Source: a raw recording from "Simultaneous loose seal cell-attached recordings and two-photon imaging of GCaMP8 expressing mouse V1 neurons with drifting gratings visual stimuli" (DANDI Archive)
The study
The authors test green calcium sensors (jGCaMP8s/m/f, jGCaMP7f, XCaMP-Gf), delivered by AAV to mouse primary visual cortex, combining two-photon imaging with loose-seal recording of one neuron to ask how quickly and sensitively fluorescence reports action potentials.

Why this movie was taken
It is one recording of many, not chosen for what it shows, and may be uneventful. Lightly anaesthetised male mouse 479572, layer 2/3, logged depth 98 µm, jGCaMP8s (brighter as calcium rises) in cell bodies and neuropil. Top panel: fluorescence, fixed contrast. Bottom panel: the same field as dF/F against each pixel's 25th percentile in this clip, extra smoothing, black -21.7% to white +136.1%. The pipette-recorded pyramidal neuron lies about 16% from the left and 43% from the top of each panel. Pixels 0.39 µm. Imaged at 122 Hz, 30 raw frames averaged per frame (about 0.25 s), so single-spike timing is blurred; 243 frames, 0 to 59.52 s, excerpted from a longer recording. Authors' motion correction; no bleaching correction. Full-field gratings (0.05 cycles/degree, 1 Hz), 2 s each, start at 1.7 s and every 4 s: 135, 45, 0, 45, 270, 135, 180, 90, 0, 180, 225, 270, 315, 225, 90°; the last runs past the clip's end.

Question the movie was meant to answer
Does fluorescence change in the recorded neuron, other cells or neuropil, when and where, and how does it relate to the gratings and the recorded neuron's spikes?

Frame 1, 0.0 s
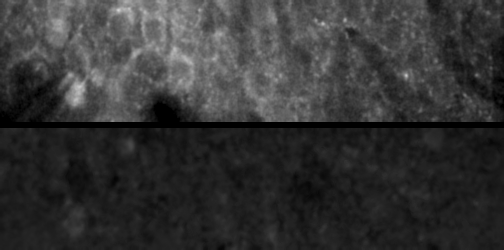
This is layer 2/3 of mouse visual cortex, where pyramidal cell bodies sit in a dense neuropil of dendrites, axons and synapses. When a neuron fires, voltage-gated channels admit calcium, which binds jGCaMP8s and brightens it; pumps and exchangers then clear the calcium and the signal fades. Many cells here respond best to particular grating orientations or directions, so successive gratings should recruit different subsets, while the neuropil sums many inputs.

Several somata appear as rings because the sensor fills the cytoplasm and largely spares the nucleus. A few profiles are bright throughout, notably the one just below the recorded neuron; nuclear sensor from heavy expression or high resting calcium could explain that, so its brightness alone is not evidence of firing. The dark bands and hole are probably blood vessels, or shadows cast by vessels or the pipette.

The first grating has not started, and the network looks quiet: dF/F is near baseline almost everywhere. The dim, ring-like recorded neuron sits slightly below its own low reference, and the pipette logs no spikes in this first second, so the optical and electrical signals agree. The bright neighbour and a patch by a ring-shaped soma near the upper edge are slightly raised, perhaps from weak earlier activity.

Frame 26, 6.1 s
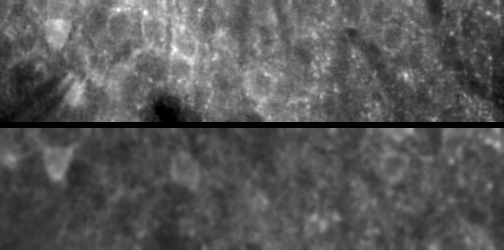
The network moves from near silence into brief, shared bouts of activity, with different neurons taking part in each. The first, at 1.5 s, precedes every grating, so it is spontaneous: a tapered mid-field soma leads as neuropil rises, and the recorded neuron joins weakly, with three spikes logged between 1 and 2 s. Early in the first grating (135°) only one soma and its process, near the upper edge, brighten weakly; neuropil sinks until about 3 s, and a lower-edge soma and its process are mildly active from 3.2 s.

At 4.2 s, about half a second after that grating ends, neuropil rises broadly and a mid-field triangular soma lights up with its processes. The recorded neuron rises weakly then, and again at 4.9 s when neuropil is back at baseline, consistent with four logged spikes between 4 and 5 s. An upper-edge cell and, at 5.4 s, a ring-shaped soma right of the vessel-like hole follow.

Now, 0.4 s into the 45° grating, the neuropil is up again, with punctate patches that are probably boutons or dendrites. A triangular soma touching the recorded cell on its left and a ring-shaped soma on the right respond. This fits visual drive, but one trial cannot exclude a spontaneous anaesthesia-related up state. The recorded neuron stays darker than its surroundings. Its bright neighbour rises no more than the neuropil, supporting a static cause for its brightness.

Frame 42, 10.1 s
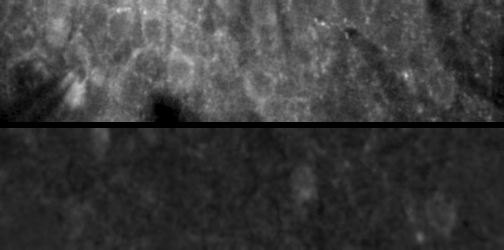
The recorded neuron shows its first strong calcium transient. Near baseline at 7.4 s, late in the 45° grating, it fills the soma as a ring around the dimmer nucleus by 8.1 s, about 0.4 s after offset, nearly doubles to a peak at 8.4 s, has halved by 8.9 s and is almost gone by 9.3 s. A burst is the cause: the pipette logs nine spikes between 8 and 9 s, against one in the second before. Neuropil barely rises, so this is the cell's own firing, either an off response or spontaneous.

Its neighbours act on their own schedules. The triangular soma peaks with the neuropil near 6.9 s and fades to near its surroundings by 8.1 s; a lower-edge soma and its dendrite light up with it and again at 7.9 s, then fade over about a second, while a mid-field cell flashes near 7.4 s. The neuropil collapses before the grating ends, and at 10.1 s, 0.4 s into 0°, it is near baseline with only a few weakly active somata. That contrast with 45° at the same latency suggests tuning or, probably, changing network state.

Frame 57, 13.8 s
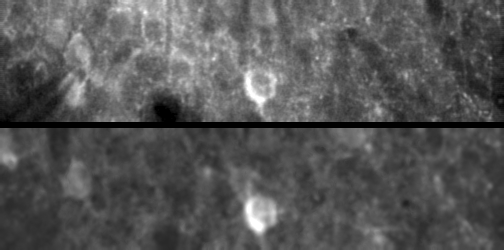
The network falls into a deep lull, then re-enters a shared active bout. During the 0° grating only scattered cells and small processes flicker. By 11.8 s, just after offset, the whole field sits below its usual reference, and it stays there to about 13 s. This fits withdrawal of synaptic drive in a probable down state, although a slight focus shift could contribute. The recorded neuron is silent too: the pipette logs no spikes from 9 to 13 s.

Recovery starts before the next stimulus: at 13.3 s two upper-edge somata are active, one with a process, and at 13.5 s a compact structure at the lower edge, right of centre, flashes strongly. All are fading by 13.8 s as neuropil rises broadly. A ring-shaped soma right of the vessel-like hole, nearly silent at 13.3 s, is now the strongest responder, with calcium extending into its processes, probably reflecting a burst.

The recorded neuron shows a second, moderate transient, beginning at 13.3 s, with seven spikes logged between 13 and 14 s; its bright neighbour rises no more than neuropil. The second 45° grating began only about 0.1 s ago, so spontaneous recovery, perhaps boosted by the stimulus, explains this better than tuning alone.

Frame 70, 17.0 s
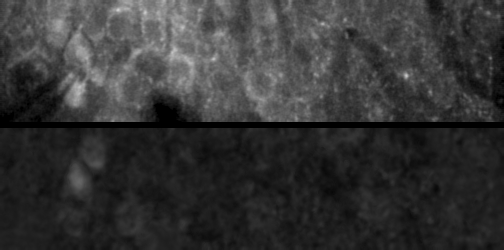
The network passes activity between small, changing groups of neurons, then falls quiet again. The strongly active ring-shaped soma loses over half its signal by 14.3 s and the recorded neuron returns to its surroundings, showing how quickly calcium clearance and sensor unbinding end a response. Within the 45° grating, a lower-edge soma and its dendrite, an upper-edge soma and two ring-shaped cells brighten together at 14.8 s, then largely fade by 15.2 s.

After grating offset (15.7 s), the upper-edge soma fires again at 16.0 s, probably in a separate burst. The recorded neuron, faintly raised then, jumps at 16.2 s to its strongest transient so far, together with the cell touching it at the upper right, while neuropil peaks at only about a quarter of its level. Thirteen spikes logged between 16 and 18 s confirm renewed firing. Shared input could explain this pairing; one coincidence cannot show a connection. Both have lost about half by 16.7 s and are fading at 17.0 s, as neuropil sinks to its reference.

The recorded neuron has now risen after both 45° gratings, but also before the second, so an off response remains possible and spontaneous bursting equally plausible.

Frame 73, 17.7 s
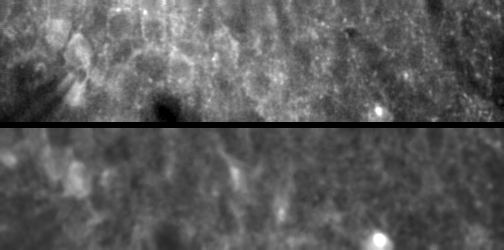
The network leaves its lull and enters another shared active bout, and it does so before the fifth grating. The neuropil is still near its reference at 17.2 s, has risen across the field by 17.5 s and climbs a little further at 17.7 s, just as the 270° grating begins. This start is therefore spontaneous, probably a down-to-up state switch, although a delayed off effect cannot be excluded.

Within the bout, a compact structure at the lower edge, right of centre, brightens strongly by 17.5 s; its small core and halo suggest a dendrite or part of a soma carrying a burst-sized calcium load. A mid-field tapered profile with a branching process follows by 17.7 s.

The recorded neuron had nearly returned to baseline at 17.2 s, then rises again with the neuropil, probably through renewed spiking, with some contribution from neuropil light possible. The cell touching it from above does not clearly rejoin, so their earlier pairing was not fixed. A slight focus shift may exaggerate some fine processes.

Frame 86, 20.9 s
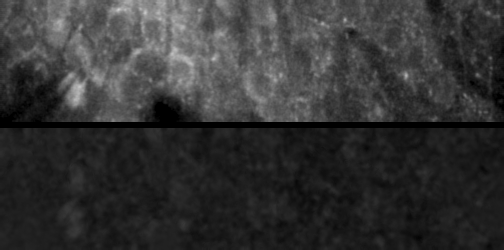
The shared bout outlasts its brief somatic bursts, then the network drops back into a lull before the next grating. By 18.2 s, 0.5 s into 270°, the recorded neuron has lost its transient and the lower-edge structure has fallen to about half its peak, while a small profile at the left edge, which peaked at 18.0 s, is still active. Neuropil stays raised through 18.9 s, outlining darker, unresponsive somata: axons and dendrites carry calcium while most local cell bodies are not firing strongly. The pipette agrees, logging no spikes between 18 and 19 s.

Activity dips at 19.2 to 19.7 s, then partly recovers. The recorded neuron brightens at 19.9 s, 0.2 s after offset, peaks at 20.2 s well above its surroundings and is fading at 20.4 s; four spikes between 19 and 20 s and one in the next second account for it. By 20.9 s the whole field has fallen to or slightly below its reference, probably another down state.

This is the recorded neuron's third clear post-offset rise, after two 45° trials and a weak one after 135°, but it was flat after 0°. An off response gains some support, yet the coincident neuropil recovery keeps spontaneous activity possible.

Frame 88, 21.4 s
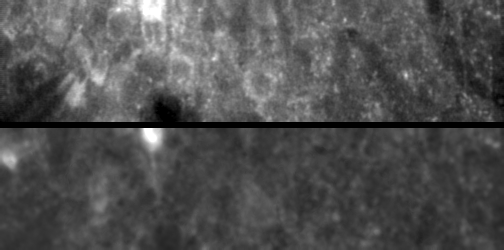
The network leaves its lull for a new active bout, again before a grating: the second 135° stimulus starts at 21.7 s, and 270° ended 1.7 s ago. A spontaneous down-to-up transition is therefore the likeliest cause, with a very late off effect less so.

One soma, cut by the upper edge, leads. It is only faintly raised at 21.2 s, as the neuropil begins to lift from its trough, then exceeds the dF/F display range by 21.4 s. Such a steep, large rise suggests a burst. A thin process leading from it into the field also brightens, probably a dendrite admitting calcium as spikes back-propagate.

A left-edge cell responds more modestly, and the ring-shaped mid-field soma and its surroundings rise weakly, while neuropil climbs moderately.

The recorded neuron shows no distinct transient. The weak elevation beside it belongs mainly to an adjacent profile on its right, so this bout's start has not clearly recruited it.

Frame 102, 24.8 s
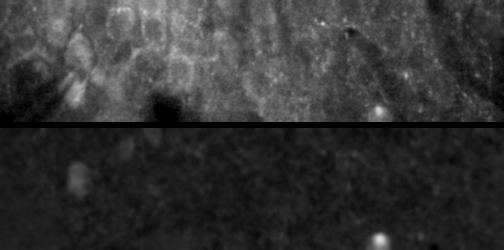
The recorded neuron finally joins this bout, with its strongest calcium transient so far. It shows no distinct transient at 21.4 s, brightens at 21.6 s as the 135° grating begins, and peaks at 21.9 s, when its soma and a short process from its base are bright. The pipette logs ten spikes between 21 and 22 s and none in the next second, so the burst ends within about 0.3 s of grating onset. Calcium halves in about half a second, leaving only a residue at 22.6 s and none by 23.6 s.

The neuropil collapses during the same grating, yet a lower-edge soma and its dendrite brighten at 22.6 s, fade, then partly recover at 23.6 s: single cells can still fire in a lull.

After offset, the neuropil rises briefly and the recorded neuron fires again, peaking near 24.3 s and fading by 24.8 s. A compact lower-edge structure, probably the one seen at 17.5 s, keeps its calcium longer.

The burst at 21.9 s spans grating onset, but the bout began earlier and the first 135° onset evoked no clear response here. State-gated firing, perhaps boosted by onset and then cut off by the grating, is likelier than tuning. Post-offset rises now recur, still partly entangled with neuropil.

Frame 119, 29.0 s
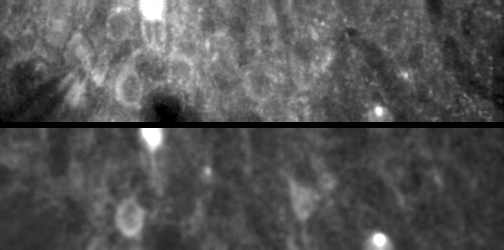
The network sinks through most of the 180° grating (25.7 to 27.7 s), then enters a strong shared bout after it ends. The recorded neuron brightens at 25.8 s as the grating begins and peaks at 26.1 s, although neuropil only just reaches its reference; four spikes logged between 25 and 26 s, and none in the next second, match a short burst cut off early in the grating. So this is its own spiking rather than surrounding light. A ring-shaped soma near the upper edge is weakly active at 27.1 s, and the field is nearly silent by 27.5 s.

By 28.0 s the recorded neuron is bright again, and an upper-edge soma with its process joins by 28.3 s. The recorded neuron peaks at 28.5 s (eight spikes between 28 and 29 s) while neuropil has slipped back to reference. At 28.8 s a triangular mid-right soma lights up with long processes. At 29.0 s the recorded neuron is only modestly above its surroundings while the upper-edge soma exceeds the display range, probably bursting further. A ring-shaped soma left of the vessel-like hole and the compact lower-edge structure join as neuropil surges; slight focus shift may sharpen the ring.

The latest post-offset rise follows 180°, although the cell stayed flat after 0°, the same orientation. Because it leads the main neuropil surge, cell-specific off drive gains support, perhaps gated by network state.

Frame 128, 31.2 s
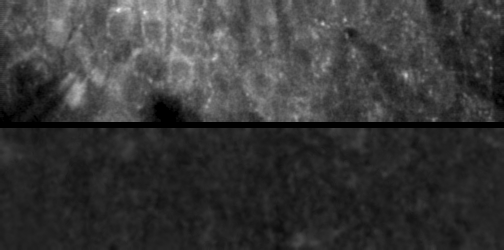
The bout shifts from somatic bursts to a field-wide neuropil wave, then shuts off during a grating. At 29.3 s, neuropil, a mid-right triangular soma and the ring-shaped soma left of the vessel-like hole are at or near their peaks; by 29.5 s the ring-shaped soma is down by about a third and the compact lower-edge structure by nearly half, while small left-edge profiles join. The upper-edge soma decays more slowly, still well raised at 30.0 s, as expected from a larger calcium load or later spikes.

Neuropil dips at 29.8 s, then rises across the field by 30.0 s, 0.3 s into the 90° grating, and peaks at 30.3 s. Darker somata and scattered bright puncta suggest synaptic input active in axons and dendrites while few local cells fire strongly. The dip and timed rebound fit visual drive, but onset may only have prolonged the ongoing up state.

By 31.2 s neuropil has collapsed to its reference although the grating runs until 31.7 s. Probable down-state withdrawal of input therefore overrides the stimulus. The recorded neuron rises only slightly above neuropil at 29.3 s, fitting two spikes between 29 and 30 s, and shows no distinct transient during the grating, when none are logged until 32 s.

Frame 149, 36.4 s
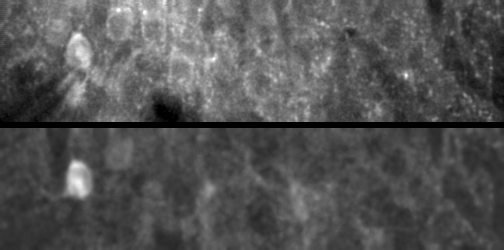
The network sinks into a down state as deep as that at 12.8 s, wakes before a grating, then enters a bout in which the recorded neuron fires hard. With no stimulus on, the field darkens through 32.0 s to a trough at 33.2 s, probably as synaptic drive is withdrawn, though focus may contribute. At 33.4 s, still before the 0° grating (33.7 s), neuropil climbs and the recorded neuron shows a small transient, with three spikes logged between 33 and 34 s. This rebound is therefore spontaneous. Neuropil levels off at 33.7 to 33.9 s, with a left-edge and a mid-field profile weakly active, and the grating does not sustain it: by 34.7 s it is near reference, the recorded neuron is silent, and only small lower-right profiles flicker.

After offset the recorded neuron rises from 35.9 s and by 36.4 s is strongly active, a bright soma around a dimmer nucleus, only slightly below its 21.9 s peak. Six spikes between 35 and 36 s and thirteen in the next, the busiest second so far, confirm sustained bursting. Neuropil and a ring-shaped neighbour rise only modestly, so scattered neuropil light cannot explain it; the bright cell below stays below the neuropil.

The first 0° trial ended in a lull without this response, so post-offset firing is probably gated by network state more than orientation.

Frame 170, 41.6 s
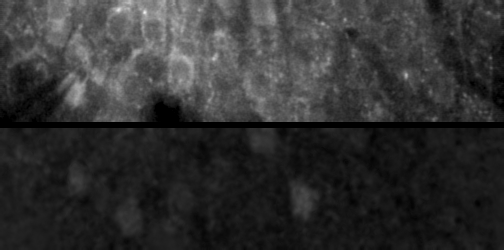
The network runs through one strong up state, shuts down during a grating, rebounds with a burst in several cells and falls silent again. The recorded neuron dips at 36.9 s, then leaps at 37.1 s to its largest transient so far, so it fires a second burst before the 180° grating starts at 37.7 s. An upper-edge soma exceeds the display range from 36.6 s, and neuropil is up across the field by 37.1 s.

With the grating on, the recorded neuron decays to a residue by 38.6 s, with no spikes logged between 38 and 39 s. Neuropil rebounds briefly at 38.1 s but falls again by 38.9 s, while a right-hand soma keeps some calcium and a different upper-edge soma flashes at 39.4 s: the stimulus does not sustain the state.

After offset (39.7 s), a mid-field triangular soma, with calcium in two processes, and a ring-shaped soma left of the vessel-like hole fire strongly, peaking near 40.6 s. The recorded neuron peaks with them, well above neuropil, with nine spikes between 40 and 41 s. By 41.6 s they are fading and neuropil is below reference, a probable down state, possibly deepened by a focus shift.

Both 180° trials now have post-offset rises; the second came with neuropil recovery, so off drive and network gating probably combine.

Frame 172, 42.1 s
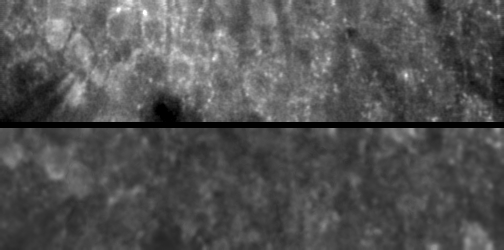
The network leaves its lull abruptly, and this time the rise follows a grating. The 225° stimulus starts at 41.7 s. At 41.8 s the neuropil is still low, only slightly lifted with a faint left-edge patch, but by 42.1 s it has risen across the whole field. That delay of at most 0.4 s fits visual input triggering an up state from a receptive, silent network. The first 45° onset and, from a dip, the 90° onset saw similar rises, but spontaneous bouts also start this fast.

Axons and dendrites carry most of the calcium, seen as sharpened puncta, while few somata stand out. The triangular soma touching the recorded neuron on its left brightens most clearly nearby, as it did in the first 45° grating, alongside left-edge and lower-right patches. Since 45° and 225° share an orientation, it may be orientation-tuned, although it ignored the second 45°. The recorded neuron, still holding a residue, is only modestly raised, so neuropil light could account for much of it. The mid-field triangular soma and the ring-shaped soma left of the vessel-like hole have lost their earlier transients and do not rejoin.

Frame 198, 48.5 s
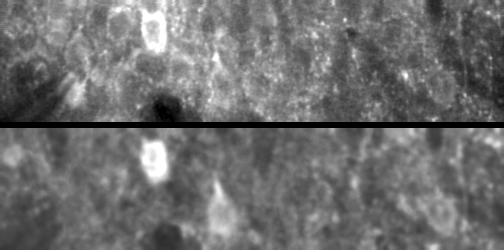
The network stays partly active for six seconds, and successive surges recruit different neurons. The 225° surge peaks at 42.3 s, when a soma at the lower-right corner fires strongly. Neuropil then eases within the grating without returning to reference, and a lower-edge soma and its process are active near 43.0 s. From 44.0 s, 0.3 s after offset, neuropil is up again with a strongly active ring-shaped soma near the upper edge, then a tapered mid-field profile and a compact bright spot, probably a dendrite or large bouton. At 45.3 s the soma cut by the upper edge exceeds the display range, with calcium in a descending process, and decays slowly through the next grating. Neuropil pauses only briefly at the 270° onset, then climbs again by 46.0 s to a plateau near 46.7 s, which fits either drive or the ongoing state.

After a partial dip, neuropil surges at 48.5 s, 0.8 s after offset. The ring-shaped soma just below that cell now probably bursts, its cytoplasm saturating around a dimmer nucleus, while a triangular soma with a tapering dendrite and a right-hand soma join.

The recorded neuron barely exceeds its surroundings in these surges, matching a sparse record: three and four spikes in the two seconds from 44 s, none from 46 to 48 s. Such weak post-offset firing argues against a fixed off response.

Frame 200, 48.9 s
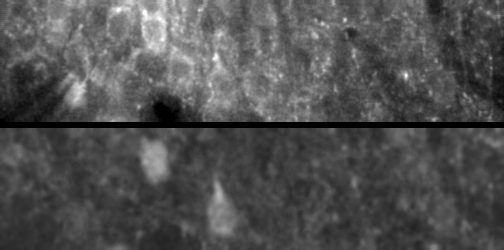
The post-offset bout is ending, and the firing cells outlast the synaptic activity around them. At 48.7 s neuropil is still raised, but by 48.9 s it has fallen across the field, about 0.8 s before the 315° grating. No stimulus change coincides with this, so the up state has probably ended spontaneously.

The ring-shaped soma is already past its peak at 48.7 s and drops steeply by 48.9 s, suggesting its burst has stopped and clearance dominates. Its dF/F also loses the dimmer centre: calcium probably reaches and leaves the nucleus more slowly than the cytoplasm, although smoothing and the earlier saturation could contribute.

The triangular soma peaks later. Calcium in the base of its tapering dendrite strengthens at 48.7 s, probably as further spikes back-propagate, then fades without vanishing. The right-hand soma loses nearly all its smaller transient. The recorded neuron stays without a distinct transient, so this entire bout has apparently passed without a strong burst there.

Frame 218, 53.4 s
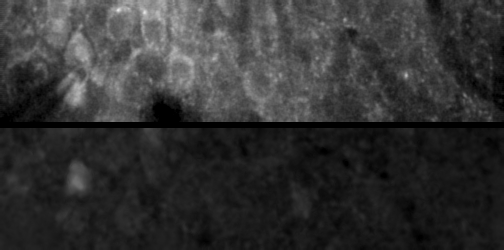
The network rekindles briefly, shuts down during the 315° grating (49.7 to 51.7 s), then wakes into a bout led by a powerful recorded-neuron response. At 49.4 s, before the grating, the ring-shaped soma nearly doubles again and the tapering triangular soma rises with it, so both fire a second time; neuropil and the recorded neuron rise modestly, with four spikes between 49 and 50 s. By 50.4 s neuropil is at reference and the somata are almost spent despite the grating. Only faint patches are active at 51.2 s, and the recorded neuron logs no spikes between 50 and 51 s.

By 51.9 s, 0.2 s after offset, neuropil has risen and calcium forms a moderate ring in the recorded neuron. It peaks at 52.1 s, dips, then nears the display ceiling at 52.6 s, far above its surroundings: at least two bursts, with fifteen spikes over 51 to 53 s. The ring-shaped soma left of the vessel-like hole and a mid-right triangular soma join more weakly, as they did at 29.0 and 40.6 s, hinting at a recurring ensemble; the soma cut by the upper edge follows at 52.9 s.

At 53.4 s neuropil is below reference. The recorded neuron keeps a residue without its dimmer centre, probably slower nuclear clearance. Another post-offset burst strengthens off drive, while state gating still fits the trial-to-trial differences.

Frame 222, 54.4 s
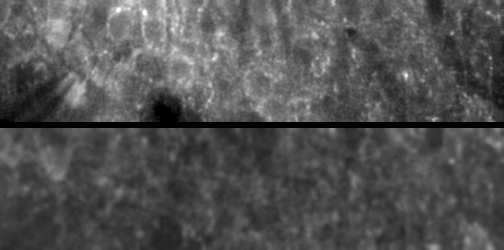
The network leaves its lull just after the second 225° grating starts at 53.7 s, repeating its response to the first. Neuropil is below reference at 53.6 s, lifts slightly by 53.9 s, has risen across the field by 54.1 s and climbs a little further by 54.4 s. Matching latency and pattern at both 225° onsets strengthen the case for visually triggered input, though two trials cannot establish tuning, and a silent network preceded both.

Calcium again sits mostly in puncta, probably boutons and dendrites, with no strong somatic burst. The triangular soma touching the recorded neuron on its left responds again, above the neuropil, and a lower-right patch strengthens, while a left-edge patch peaks at 54.1 s and then weakens. The triangular soma has now joined at both 225° onsets and during the first 45° grating, the same orientation, but not the second, so it is a candidate orientation-tuned cell whose response depends on state.

The recorded neuron keeps a small residue at 53.9 s, and by 54.4 s it is indistinguishable from the neuropil; no spikes are logged between 53 and 55 s. The same input that reaches the neuropil has not driven this cell.

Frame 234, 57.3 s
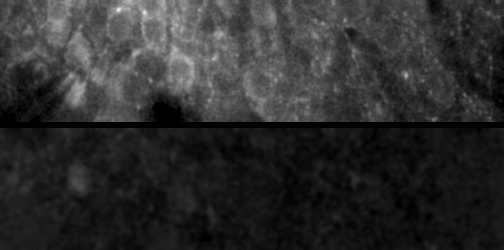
The recorded neuron fires strongly around the end of the 225° grating, then the network falls into another deep lull. The onset-driven neuropil rise has mostly faded by 54.8 s, within the grating, and only partly recovers by 55.3 s, when the recorded cell is still flat. By 55.8 s, 0.1 s after offset, calcium forms a moderate ring in its soma, and at 56.1 s the soma reaches the display ceiling and calcium marks a short basal process. Ten spikes logged between 55 and 56 s, and three in the next second, confirm a multi-spike burst.

The cell peaks before the main neuropil surge at 56.3 to 56.6 s, so scattered neuropil light cannot explain it. A ring-shaped soma right of the recorded cell, above the vessel-like hole, joins moderately. The rise spans the offset, and averaging cannot show whether offset triggered the first spikes. The first 225° offset evoked only weak firing here, so off drive, if present, varies with state.

By 56.8 s the neuron has lost over half its signal; by 57.3 s it keeps a residue while neuropil sits below reference, a probable down state, perhaps deepened by a focus shift.

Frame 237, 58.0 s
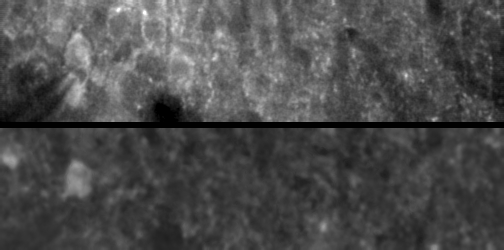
The recorded neuron fires again before the network's main upswing, then the whole neuropil joins. At 57.6 s only a fading residue remains in its soma and neuropil sits below reference. By 57.8 s, about 0.1 s into the second 90° grating, calcium forms a fresh ring around the dimmer nucleus while neuropil has barely lifted. New cytoplasmic entry, probably from renewed spiking, explains this better than scattered light. By 58.0 s the centre has filled, consistent with slower nuclear calcium, although surrounding neuropil light probably adds to the further rise.

Neuropil is now raised across the field, with bright left-edge and lower-right patches. Onset input acting on a silent network fits, as after both 225° onsets, though a spontaneous up state could start similarly, and a slight focus shift may sharpen the puncta.

The first 90° onset raised neuropil without a distinct transient here. This neuron's spiking therefore still looks state-dependent, and averaging cannot show whether its first spikes preceded the stimulus.

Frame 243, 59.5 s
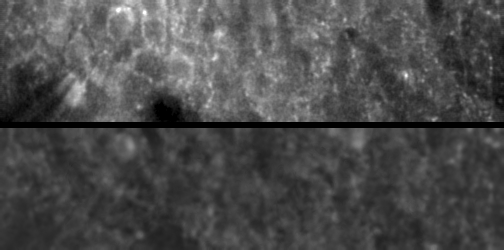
The recorded neuron stops firing as the 90° grating continues, and the shared activity then weakens. From its 58.0 s peak the cell falls to near its surroundings by 58.5 s, although neuropil stays raised, so neuropil light was only a minor part of the transient. The pipette logs no spikes after 58 s: the grating that lifted the neuropil was accompanied by silence in this cell. The dimmer centre falls a little more slowly than the cytoplasm until 58.5 s, fitting delayed nuclear calcium.

Other elements follow their own schedules: a small lower-right profile peaks near 58.5 s, then fades, while a broad patch near the right edge peaks at 58.8 s. Neuropil drops to about half by 59.3 s but does not reach its reference. A ring-shaped upper-edge soma is weakly active, and another upper-edge patch brightens at 59.5 s.

Across the clip, gratings sometimes seem to trigger shared activity but rarely sustain it. The recorded neuron follows the gratings more closely than the neuropil does: it logs only five spikes in the fifteen whole-second bins starting 0.3 s after onset, but 76 in the fourteen bins starting 0.3 s after offset. Grating suppression, off drive or rebound could all produce this, with network state probably setting the size; direction tuning needs more trials.

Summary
Layer 2/3 neurons admit calcium when they spike, and jGCaMP8s brightens until the calcium is cleared. Neuropil combines signals from many axons and dendrites. The network alternated irregularly between field-wide active bouts and lulls, probably up and down states, with different somata firing in each bout. Some bouts began before gratings (1.5, 13.3, 17.5, 21.2, 33.4 s), others just after onset (5.9, 42.1, 54.1, 58.0 s) or after offset (4.2, 40.3, 48.2 s). Neuropil often collapsed with the grating still on (7.6, 22.9, 31.2, 50.4 s), so stimulation did not sustain the active state.

The recorded neuron brightened clearly near 8.4, 13.8, 16.2, 17.7, 20.2, 21.9, 24.3, 26.1, 28.5, 36.4, 37.1, 40.6, 52.1, 52.6, 56.1 and 58.0 s, most strongly at 56.1, 37.1, 52.6 and 21.9 s, and weakly near 1.5, 4.2–4.9, 33.4, 44.3 and 49.4 s. Large transients roughly halved in half a second. Its constantly bright neighbour only followed the neuropil, so expression or resting calcium probably explains that brightness.

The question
Largely answered. Fluorescence clearly changes in the recorded neuron, in other somata (13.8, 29.0, 40.6, 45.3, 48.5 s) and in neuropil.

The recorded neuron is related to gratings in general. Its signal above the local surround was higher in the 1.6 s after offset than during the grating in all fourteen complete cycles, whatever the direction, although the size varied greatly and two offsets (11.7, 31.7 s) led only into down states. Neuropil, averaged over the same windows, showed no such preference; it rose loosely after both onsets and offsets. Repeats of one grating differed, so direction tuning cannot be claimed.

Its calcium follows its spikes. Seconds with seven or more logged spikes carry, or lead straight into, the clear transients, and peak fluorescence per second correlates with spike count (about 0.66). One to four spikes often left little or no visible rise above neuropil. Averaging and one-second counts prevent single-spike timing.

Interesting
1. The recorded neuron is nearly silent during gratings: five spikes in fifteen whole-second bins starting 0.3 s after onset, against 76 in fourteen bins starting 0.3 s after offset. It could be suppressed by contrast, a type reported in mouse visual cortex (PMC6119723), driven by offset, or rebounding from inhibition, as pyramidal cells can after optogenetic drive of interneurons in anaesthetised mouse V1 (PMC12369306). I am fairly confident of the timing, unsure of the cause. Varied grating durations, sizes and blank trials, with membrane-potential recording, would test it.

2. Onset sometimes raised neuropil from a quiet network (5.9, 42.1, 54.1, 58.0 s) but not at 1.7 or 49.7 s, each just after another bout. A network that has just been active may be briefly refractory. Confidence is low, because neuropil did rise at 30.0 s straight after a bout. State-triggered stimuli with field-potential recording would test it; a focus monitor would exclude axial motion.

3. The ring-shaped soma left of the vessel-like hole fired in three bouts (29.3, 40.6, 52.6 s), each time with the mid-right triangular soma and close to a recorded-neuron transient. After subtracting neuropil it correlates with the triangular soma (about 0.6) more than with the recorded neuron (about 0.3). They could form an ensemble or share input. Confidence is low; full-rate correlations and targeted stimulation would separate these.

